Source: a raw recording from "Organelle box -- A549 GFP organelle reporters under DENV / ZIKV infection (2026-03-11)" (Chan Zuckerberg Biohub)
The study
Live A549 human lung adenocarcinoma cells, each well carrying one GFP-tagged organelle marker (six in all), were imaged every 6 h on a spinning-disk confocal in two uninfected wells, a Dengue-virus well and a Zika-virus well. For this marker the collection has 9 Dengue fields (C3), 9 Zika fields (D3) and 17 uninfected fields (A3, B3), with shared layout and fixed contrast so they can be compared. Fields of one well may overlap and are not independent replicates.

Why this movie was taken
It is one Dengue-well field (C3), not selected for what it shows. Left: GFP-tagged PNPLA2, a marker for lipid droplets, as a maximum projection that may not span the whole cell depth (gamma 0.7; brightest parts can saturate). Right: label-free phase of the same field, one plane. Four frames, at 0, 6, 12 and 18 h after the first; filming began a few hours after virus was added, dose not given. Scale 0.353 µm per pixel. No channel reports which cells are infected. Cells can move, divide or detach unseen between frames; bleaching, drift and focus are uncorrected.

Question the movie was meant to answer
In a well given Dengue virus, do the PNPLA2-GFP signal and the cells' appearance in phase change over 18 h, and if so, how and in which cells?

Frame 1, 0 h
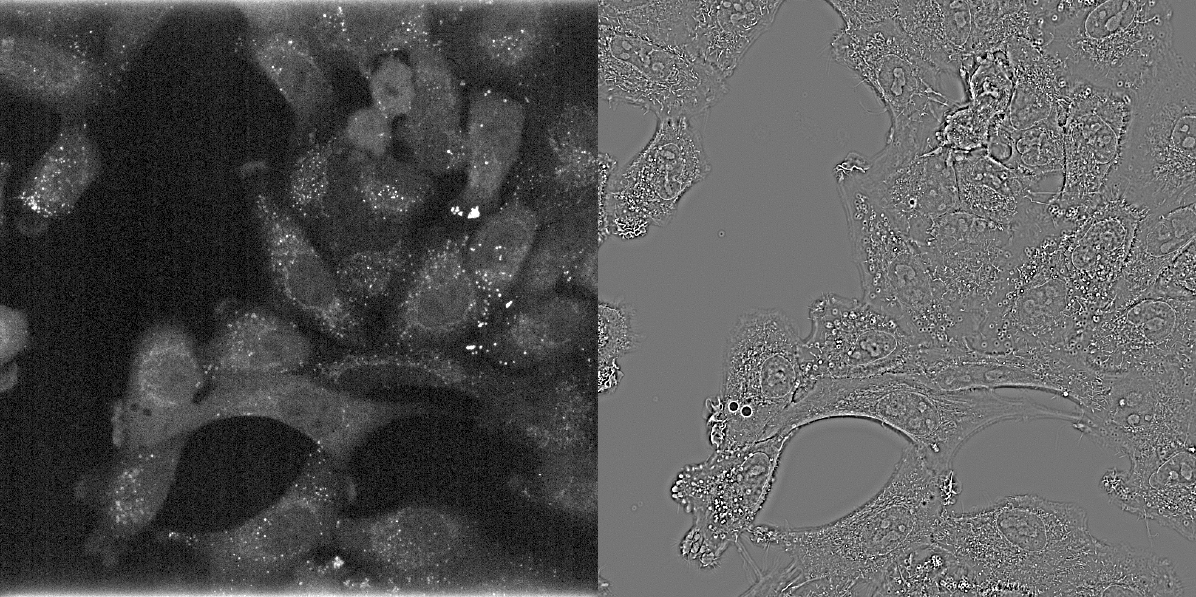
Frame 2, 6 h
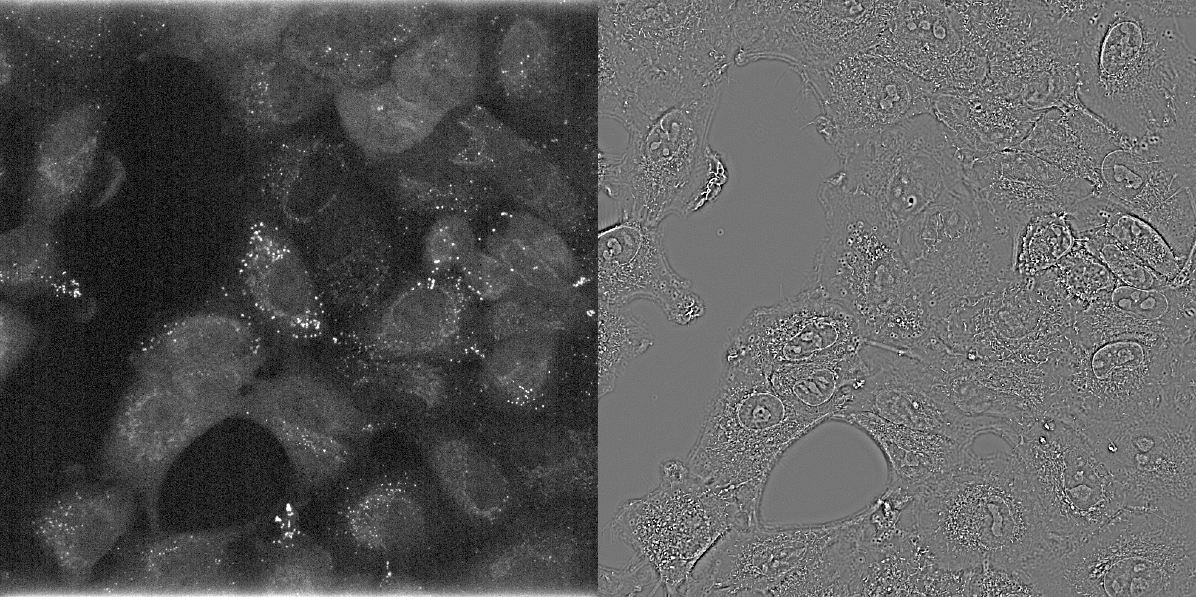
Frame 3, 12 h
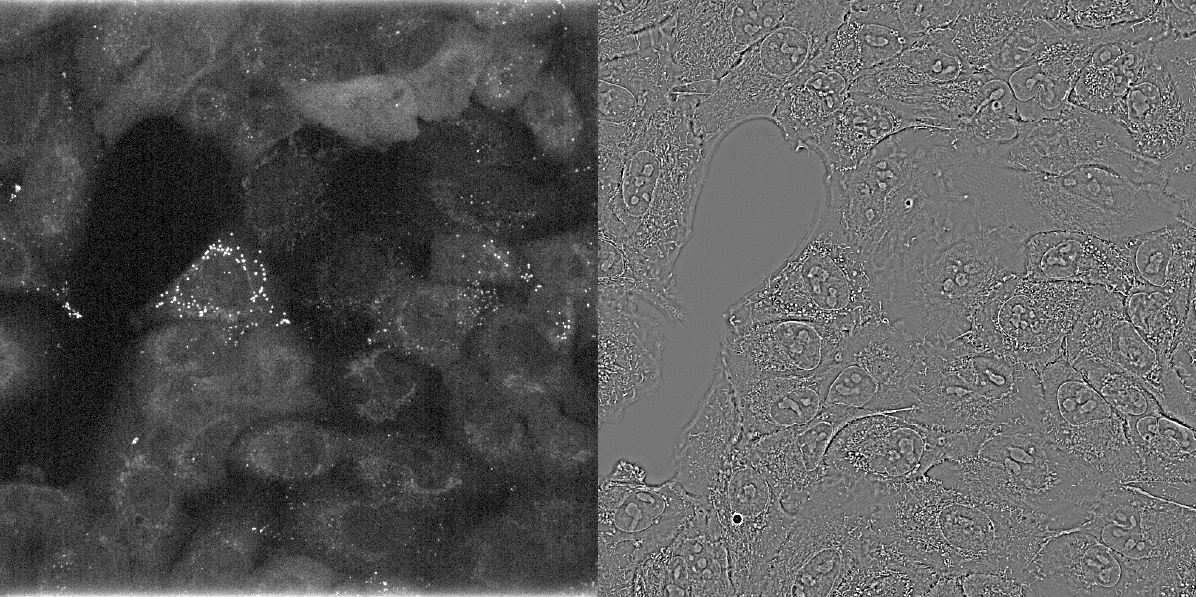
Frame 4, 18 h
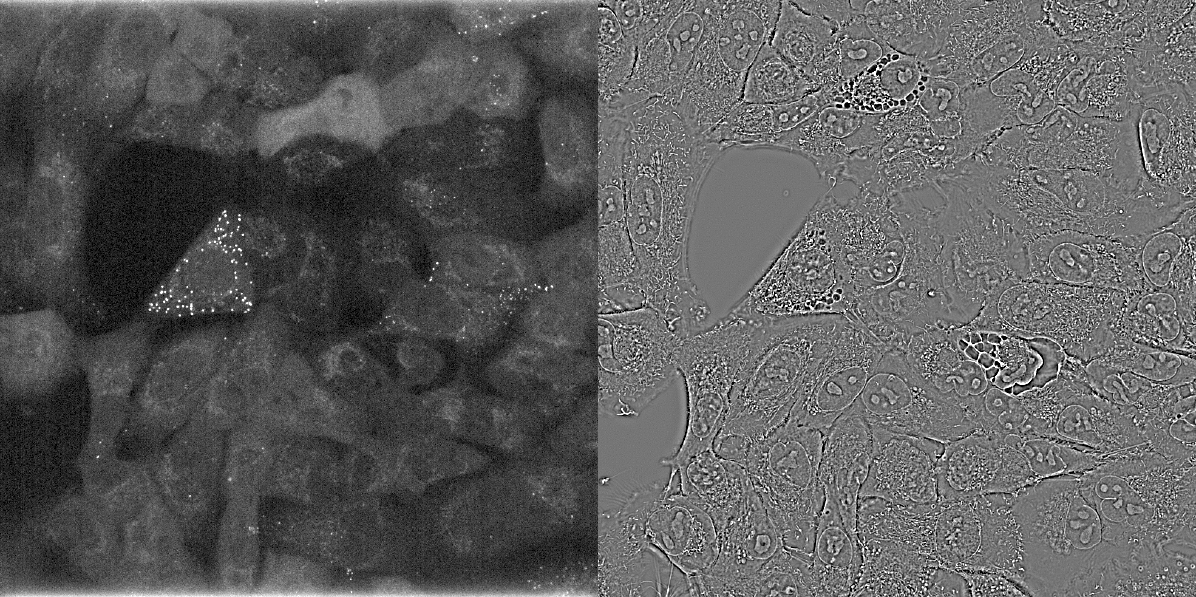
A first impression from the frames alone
Abrupt heavy vacuolation of two separated cells, in two forms that may be stages of one process. Between 12 and 18 h two non-adjacent cells become packed with phase-dilute vacuoles while their direct neighbours look normal. One has many small, fairly uniform vacuoles around the nucleus; the other has larger ones pressed together, some merged, plus a long curved one. This could be one swelling-and-fusion process caught at two stages. Flaviviruses remodel ER, and Zika drives ER-derived vacuolation in other cells, but endolysosomal swelling, macropinosome fusion or stress would look similar. The scattered, all-or-none pattern suits a cell-by-cell cause such as infection better than a well-wide one, but this is inference from two cells in one field.

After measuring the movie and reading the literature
A few virus-well lung cells suddenly fill with vacuoles
In the last frame of one dengue-well movie, two separated lung cells (and, less certainly, a third) out of about fifty are filled with clear bubbles not seen six hours earlier, and one Zika-well cell looks similar, but too few uninfected cells were examined, all in less crowded fields, to say that the virus is the cause.

What cannot be tested comes first. Nothing here reports infection or labels vacuole membranes, frames are 6 h apart, and no uninfected field of equal crowding was available. Cause and mechanism are therefore open.

What is seen is clear. At 18 h in this dengue-well field, two well-separated A549 cells of roughly fifty are packed with vacuoles among neighbours that mostly look ordinary. One (C1) has many small vacuoles round its nucleus, median 1.6 µm, where the same detector finds none at 12 h. The other (C2) has polygonal compartments behind thin walls and a crescent-shaped space round a compact body. A third cell (C3), on the gap edge, gains dark spots too, but is rich in lipid droplets and uncertain.

It repeats in one of five other movies: a single Zika-well cell takes on the large form between 12 and 18 h. Two further fields of the same dengue well and two uninfected fields show none. This does not single out virus. About 4 of 180 cells in virus wells against 0 of 55 uninfected cells, counted by eye, is compatible with an equal rate (chance of zero about 0.34). The two positive fields are also the most crowded, 0.95 covered against 0.61-0.82 in the others.

Several measurements weaken the intracellular-vacuole reading. C2's spaces contain as little GFP as small patches of bare ground between cells, so fluid pockets round a shrinking cell, or one cell inside another, remain possible; closed septa argue against this. The Zika cell's spaces are less clean in GFP. In C1, GFP dips at the vacuoles, unlike bright droplets in two movies, but dark dots in a droplet-rich cell of another field dip as well, so defocused droplets are unlikely rather than excluded. Projection cannot create the phase pattern, since phase is one plane; a plane change could expose existing vacuoles, though neighbouring nuclei are sharp in both frames.

Vacuolation by flaviviruses is known: Zika in myoblasts and neural progenitors, reviewed with ER origin, and dengue in blood mononuclear cells. The key Zika paper was unreadable. A549 cells also vacuolate under a drug without virus. The record has no paper.

I confirm the observation and cannot tell its cause. Infection of those cells is about 35% likely, virus-independent stress or crowding about the same. That the two forms are stages of one fusion process is a guess. A blind count in equally crowded uninfected fields, with viral antigen and ER and endosome labels on the same cells, would decide.

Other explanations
1. Stress or crowding-linked vacuolation independent of virus (endolysosomal swelling, macropinosome fusion), about 0.35. For: 2 of 2 positive fields are the most crowded; A549 cells vacuolate by methuosis under Jaspine B. Against, weakly: the same fields at 12 h, 0.92 and 0.89 covered, showed none, but time differs too. Cannot be separated from infection here.
2. For the large form (C2 and ZIKV_1): fluid pockets round a shrinking or dying cell, or one cell engulfed by another, about 0.2. For: compact body in a ring of spaces; C2's void GFP matches small bare patches near cells; smooth holes beside the ZIKV_1 ring look like bare gap. Against: thin septa and an apparent continuous outer wall; ZIKV_1 voids (88-114) are brighter than the adjacent holes (64-72).
3. Defocused lipid droplets, about 0.1 for C1, higher for C3, negligible for C2. Against in C1: reduced GFP, no bright puncta (0 of 16), but dark dots in a droplet-rich DENV_5 cell show a dip too.
4. Imaging artefact, under 0.05. The phase is one plane, so projection cannot create the pattern, but a plane change could bring existing vacuoles into view and sharpen them; phase texture does rise with time. Neighbours' nuclei are sharp at both 12 and 18 h, and C2's voids also appear in GFP. GFP is a maximum projection, so it can hide small vacuoles but would not invent dark voids. One plane cannot show whether a compartment is closed in depth.

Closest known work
Nearest opened: PMC7508361 (passages): Zika-infected human myoblasts show strong, paraptosis-like vacuolation by EM at 48 h. Same: vacuolated cells in a flavivirus culture. Differs: Zika, muscle cells, infection and caspase tests done.
PMC6971992 (passages): review; time-lapse and EM of ER-derived vacuoles and paraptosis-like death with Zika.
PMC9555206 (passages): Zika in neural progenitors, vacuoles more numerous at 72 h; cites the same effect in HeLa cells, fibroblasts and astrocytes.
PMC8121593 (passages): dengue in whole blood, vacuolated mononuclear cells 82.5% vs 24.1% mock at 24 h. Same virus; blood cells, no virion release.
PMC9431523 (passages): Zika cytopathic effect in A549 by impedance and microscopy; passages returned do not mention vacuoles.
PMC9267113 (passages): drug-induced methuosis in A549 without virus.
PMC11166935 (passages): label-free SARS-CoV-2 imaging; droplets, not such vacuoles, in passages returned.
PMC5470047 (Monel 2017): key Zika vacuolation paper, NOT readable here, known only through papers above.
Left as new: at most a similar appearance in a few A549 cells of a dengue well, infection unproven. No paper on dengue-vacuolated A549 cells was found in these searches.

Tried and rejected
Automatic dark-blob clustering flagged C1 but missed C2 and the ZIKV_1 cell and flagged rounded or dead cells; not used for prevalence. A local-contrast screen picked all four cells, but it takes only the top 2 peaks per frame at 0-12 h and 4 at 18 h, edge peaks used some slots, and it was not truly blind because fields had been viewed; absence rests also on visual inspection. Droplet-filled cells in uninfected fields were not counted. GFP as a test of vacuole against extracellular pocket failed for C2. GFP as a test against defocused droplets is only partial. A literature search for vacuolation of untreated crowded A549 cells found nothing decisive. My first weighting of infection (0.45) was lowered to 0.35 after these checks.

